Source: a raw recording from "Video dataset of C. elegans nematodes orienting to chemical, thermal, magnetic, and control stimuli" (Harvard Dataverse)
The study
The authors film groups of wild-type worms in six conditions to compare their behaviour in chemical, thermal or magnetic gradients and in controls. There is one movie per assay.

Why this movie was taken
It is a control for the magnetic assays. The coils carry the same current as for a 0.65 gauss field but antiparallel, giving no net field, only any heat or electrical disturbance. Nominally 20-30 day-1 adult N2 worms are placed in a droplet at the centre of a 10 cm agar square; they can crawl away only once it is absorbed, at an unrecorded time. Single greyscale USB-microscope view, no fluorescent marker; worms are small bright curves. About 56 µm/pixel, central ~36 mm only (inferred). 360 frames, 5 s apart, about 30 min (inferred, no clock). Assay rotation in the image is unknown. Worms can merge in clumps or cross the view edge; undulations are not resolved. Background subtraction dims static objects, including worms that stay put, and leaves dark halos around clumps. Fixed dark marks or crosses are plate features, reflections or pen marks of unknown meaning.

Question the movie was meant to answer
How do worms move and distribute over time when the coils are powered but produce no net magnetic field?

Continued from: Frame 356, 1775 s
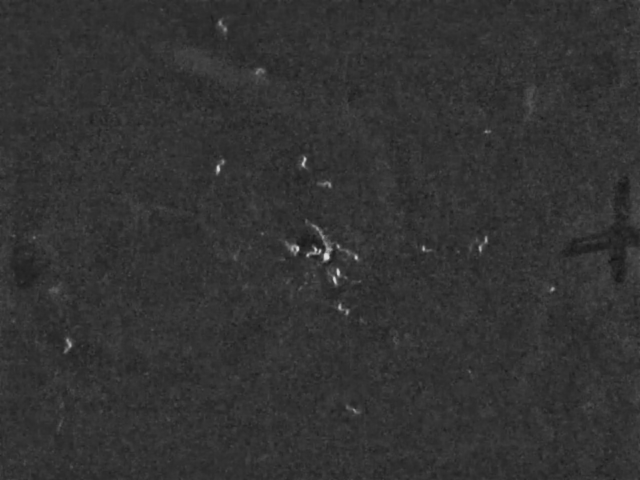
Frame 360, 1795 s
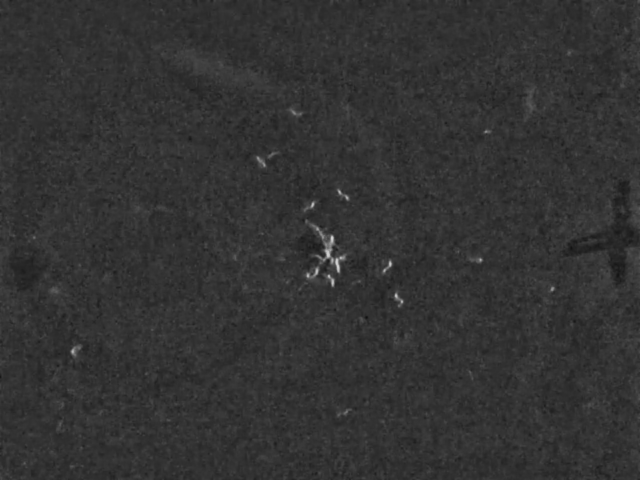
As the movie ends, the worms are still exchanging between local search and roaming, with no shared heading. The loop of 1775 s was probably two worms in contact, since two bodies separated there by 1780 s. One rounded the fixed dark mark, paused compact, then ran on; the other worms there and two or three outside returned to the rim, forming a star of bodies about 2.5 mm across. Such ready return favours local search and contact over trapping by liquid.

One worm left the cluster at about 165 µm/s, reaching 4.6 mm. Another, about 4 mm out, bent sharply and doubled back, and one farther away also reversed. The sharply bent worm 11 mm out resumed crawling and came about 2.6 mm inward, whereas the outermost, about 15 mm away on another side, moved only about 0.5 mm. Two others met 6 mm out, and one left the view after 1785 s.

About ten worms remain scattered on several sides. This fits undirected search without a net field. However, nearly all the worms seen to leave the view during the movie went over one edge, which is no nearer than the opposite one. With so few animals and uncertain identities, this lean can be neither confirmed nor dismissed.

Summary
Worms crawl by alternating dorsal and ventral muscle contractions and search by mixing forward runs with reversals and turns. At 0 s the worms were packed into a 1.4 mm mass, probably held by surface tension in the droplet. One had escaped by 225 s but curled and turned back within 20 s, and the mass loosened from about 340 s, probably as liquid was absorbed. From about 615 s one worm ran outward at roughly 280 µm/s, turned once, and left the view near 720 s.

Release then came in fits. Worms left, returned and regrouped along the rim of a fixed dark mark at the release point, forming a chain about 4 mm long at 1025 s and a dense bar by 1350 s. After 1500 s more roamed at once, with runs mostly 115-200 µm/s broken by slow phases, probably pauses or turns. The core drew out into a chain at 1665 s, broke up by 1750 s and partly re-formed. At 1795 s a star of bodies remained with about ten scattered worms. This mixture fits turn-rich local search alternating with dispersal.

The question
The movie answers it partly. With the coils powered but no net field, the worms moved at ordinary crawling speeds and left slowly and intermittently. Outliers lay on several sides at 1590, 1665 and 1795 s, and worms that were roaming together usually held different headings. Departures were nevertheless uneven: about eleven exits from the view crossed one edge and only one crossed the opposite edge, which is about equally near. This could reflect chance, repeated exits by the same animals, coil heat, electrical disturbance or another plate cue. Lone worms off food can also keep a heading without any known cue (PMC3818405).

It cannot establish or exclude a bias: worms are few, identities are lost at the edge and in contacts, and the coil axis is unknown in the image. Nor can one movie show whether current alters behaviour, which needs unpowered and net-field comparisons.

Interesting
First, worms kept regrouping along the same rim at the release point (1025, 1590, 1795 s), although others crossed the dark mark itself freely from about 700 s. Residual moisture, a track, secreted cues, the mark's edge or contact could retain them. The pattern is clear; the cause is uncertain. Fully drying the droplet before filming, or testing whether fresh worms gather on a vacated site, would separate these.

Second, local search and returns persisted to the end, whereas off-food worms in other work tend to turn less over time, though only about half of individuals show a clear switch (PMC12310198). Staggered release may also have reset each animal's search clock. I am moderately sure of the returns, not of their timing per animal. Tracking marked worms from individual release would test this.

Third, roaming worms converged, touched or nearly touched, and parted (about 1720 and 1770 s), one after a straight run at roughly 260 µm/s, and three stayed together for some 20-30 s around 1740 s. This could be chance or chemical or touch sensing. I have low confidence in attraction; encounter rates could be compared with simulated independent tracks and with sensory mutants.

